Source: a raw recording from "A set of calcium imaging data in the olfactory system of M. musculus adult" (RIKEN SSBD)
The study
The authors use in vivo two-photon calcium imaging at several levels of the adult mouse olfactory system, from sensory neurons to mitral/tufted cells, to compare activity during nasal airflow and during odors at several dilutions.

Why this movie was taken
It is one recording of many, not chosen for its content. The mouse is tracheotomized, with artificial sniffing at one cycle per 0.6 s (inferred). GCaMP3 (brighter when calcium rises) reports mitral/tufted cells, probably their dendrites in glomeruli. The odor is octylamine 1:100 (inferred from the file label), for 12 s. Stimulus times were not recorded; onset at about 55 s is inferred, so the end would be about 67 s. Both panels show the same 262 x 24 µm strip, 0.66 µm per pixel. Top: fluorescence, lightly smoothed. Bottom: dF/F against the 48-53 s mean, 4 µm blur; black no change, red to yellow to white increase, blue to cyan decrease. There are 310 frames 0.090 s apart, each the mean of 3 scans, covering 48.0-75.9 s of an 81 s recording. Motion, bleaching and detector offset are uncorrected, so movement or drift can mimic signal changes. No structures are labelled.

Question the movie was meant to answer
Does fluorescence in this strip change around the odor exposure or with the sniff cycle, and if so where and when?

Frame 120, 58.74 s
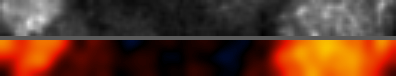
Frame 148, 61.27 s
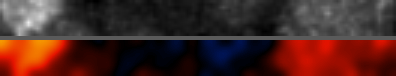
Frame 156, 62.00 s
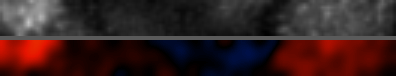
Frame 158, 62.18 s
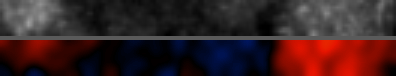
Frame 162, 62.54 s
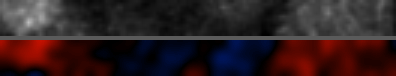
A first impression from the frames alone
The far tufts' sniff phase keeps sliding later, straight through the odor end, without resetting when their calcium rebounds. Folding the peak times in the notes on a 0.600 s cycle gives a constant phase for the brightest patch, about 0.05-0.2 s from 48.7 to 66.69 s, in air and in odor. The far patch moves from about 0.33 s into that cycle near 56 s, to about 0.37 s near 60 s and 0.45 s near 63.5 s. After the odor it sits at about 0.45-0.57 s, reaching about 0.55-0.60 s near 75 s. So the lag is not only an odor-period effect, and the far patch alone shifts. If weak drive or adaptation delayed each pulse, the strong rebound near 68.9 s should have restored an early phase, but it did not. Inference: late pulses may be timed by exhalation or by falling odor concentration within each cycle. The same latency mechanism may also be changed persistently. One sample is 0.09 s, so single peaks are coarse and the trend is what matters.

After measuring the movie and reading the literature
Sniff-locked pulses drift later, outlasting the odor
In one patch of a mouse's smell center, calcium pulses locked to each artificial sniff slid later by about 0.24 s of the 0.60 s cycle over some 20 s, in four of four repeats, and did not return to early timing when the odor ended and the patch brightened again; the cause was not tested.

The strip holds two odor-excited glomerulus-like patches with a dim middle between them. At rest the brightest patch and the middle pulse together with each 0.600 s artificial sniff, while the far patch hardly pulses. Octylamine excites both patches, the far one about 0.1 s later, and both decline over the exposure. At odor end the bright patch falls silent and the far patch rebounds to about twice rest.

The cause cannot be tested here: there is no airflow trace, no sensory-terminal or inhibitory recording, no other odor. The evidence is one patch in one field, four exposures.

The timing claim holds in 4 of 4. Against the middle as clock, the far patch lags 0.145 s soon after onset and 0.283 s at the end of exposure, then 0.355 s near 70 s and 0.380 s near 75 s (four-trial means). The bright patch, which adapts as visibly, keeps its timing during odor. Post-odor lag exceeds late-odor lag by 0.066-0.104 s in every trial, and at matched calcium exceeds odor-period lag by 0.126-0.148 s. In the exposure with a sniff clock offset by 0.17 s, the far patch moved with it.

Several results narrow the claim. The slide slows from 24 to 9 ms per second, and beyond 70 s its slope is not distinguishable from zero; most of the step at odor end is shared with the middle. Single trials are uneven after odor. The resting phase is poorly known.

Processing does not explain it. Plain peak times, background subtraction, other detrending and uninverted gamma agree; a planted fixed phase stays fixed. Averaging three scans adds only a constant delay. Lateral motion and clipping are too small, though out-of-plane movement was not measured.

Within odor, lag rises as calcium falls, as adaptation predicts; the late phase during the rebound shows that lag does not simply follow drive. Slower indicator decay gives only part of the shift. I lean to one pulse per sniff whose timing is set by a slow state that outlasts the odor. An adapting early pulse plus a persistent late one is possible, but summing the observed pulse shapes predicts more waveform distortion than is seen. Exhalation timing remains open.

The nearest paper opened reports adaptation delays of 4-24 ms; another, mitral-cell advances near 60 ms. I found no report of a slide this large, or of late phase persisting through a rebound. The probable source paper could not be read and may contain it.

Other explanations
1. Two components (about 30%): an early odor-driven pulse that adapts, plus a late pattern, for example tonic activity carved by inhibition locked to airflow, that persists after odor. For: phases of 0.145 and 0.38 s can reproduce the averaged phasors, though nearly any suitable pair can; the post-odor trough comes 0.055-0.080 s after the middle's peak. Against: summing two copies of the observed pulse shapes predicts a second harmonic of 0.16-0.33 of the fundamental at 58-64 s, observed 0.05-0.085, so this rival survives only if the components are nearly sinusoidal or differ in shape; no inhibition was recorded.
2. Post-odor pulses timed by exhalation or by falling odor within each cycle, the first reader's idea (about 15%). For: late phase plus off-rebound; off-type cells exist. Against: lag is already 0.283 s before odor end. Untestable without an airflow trace.
3. Slower calcium or indicator decay as the whole cause (about 5%). A first-order filter going from 0.1 to 1 s decay adds 0.064 s, and its ceiling is 0.15 s.
4. Pump drift, bleaching, detrending, motion, bleed-through, gamma or averaging (under 3%). Three-scan averaging spans 0.09 s and gives a constant delay, identical for all regions and times; it cannot yield a slide. The strip excerpt could hide movement out of plane, which was not measured.

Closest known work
Nearest: PMC4672005 (Sirotin 2015, opened): adaptation from first to seventh sniff delays excitatory mitral/tufted responses. Same: later timing with continued exposure. Differs: medians 4 ms, or 15-24 ms for sharp responses; awake spikes; seven sniffs; no post-odor phase in the passages read.
PMC7378796 (opened in part): in anesthetized mice odor advances putative mitral-cell peaks from 269 to 207 ms, more for higher evoked rates; putative tufted cells do not shift. Same: phase depends on drive. Differs: would predict earlier phase on rebound; no drift over seconds in the passages read.
PMC6397952 (opened in part): mitral/tufted cells selective for odor decrements; relates to the rebound, not to phase drift.
PMC8059884 (opened in part): input adapts, facilitates or is suppressed over successive inhalations; amplitude, not phase.
PMC8369031 (review, opened in part): preferred mitral/tufted phase shifts with inhalation frequency; frequency is fixed here.
PMC6597857, PMC3027679, PMC8578712, PMC3610170 (opened in part): no such drift in passages read. PMC4585128: abstract only.
Left as new: size (about 0.24 s), and late phase persisting after odor through a calcium rebound.

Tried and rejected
Pump-period error; detrending, gamma, background, bleed-through from the middle and sinusoid-fit bias; spatial mixture of early and late tufts at block scale; motion, duplicates, saturation. The two-fixed-phase phasor fit does not discriminate; a harmonic test went against it, so it was demoted from my preferred explanation. My earlier matched-calcium difference of 0.16-0.18 s, from loosely matched windows, is corrected to 0.126-0.148 s. The claim of an unchanging slide through odor end is narrowed: it decelerates and is uneven in single trials after odor.

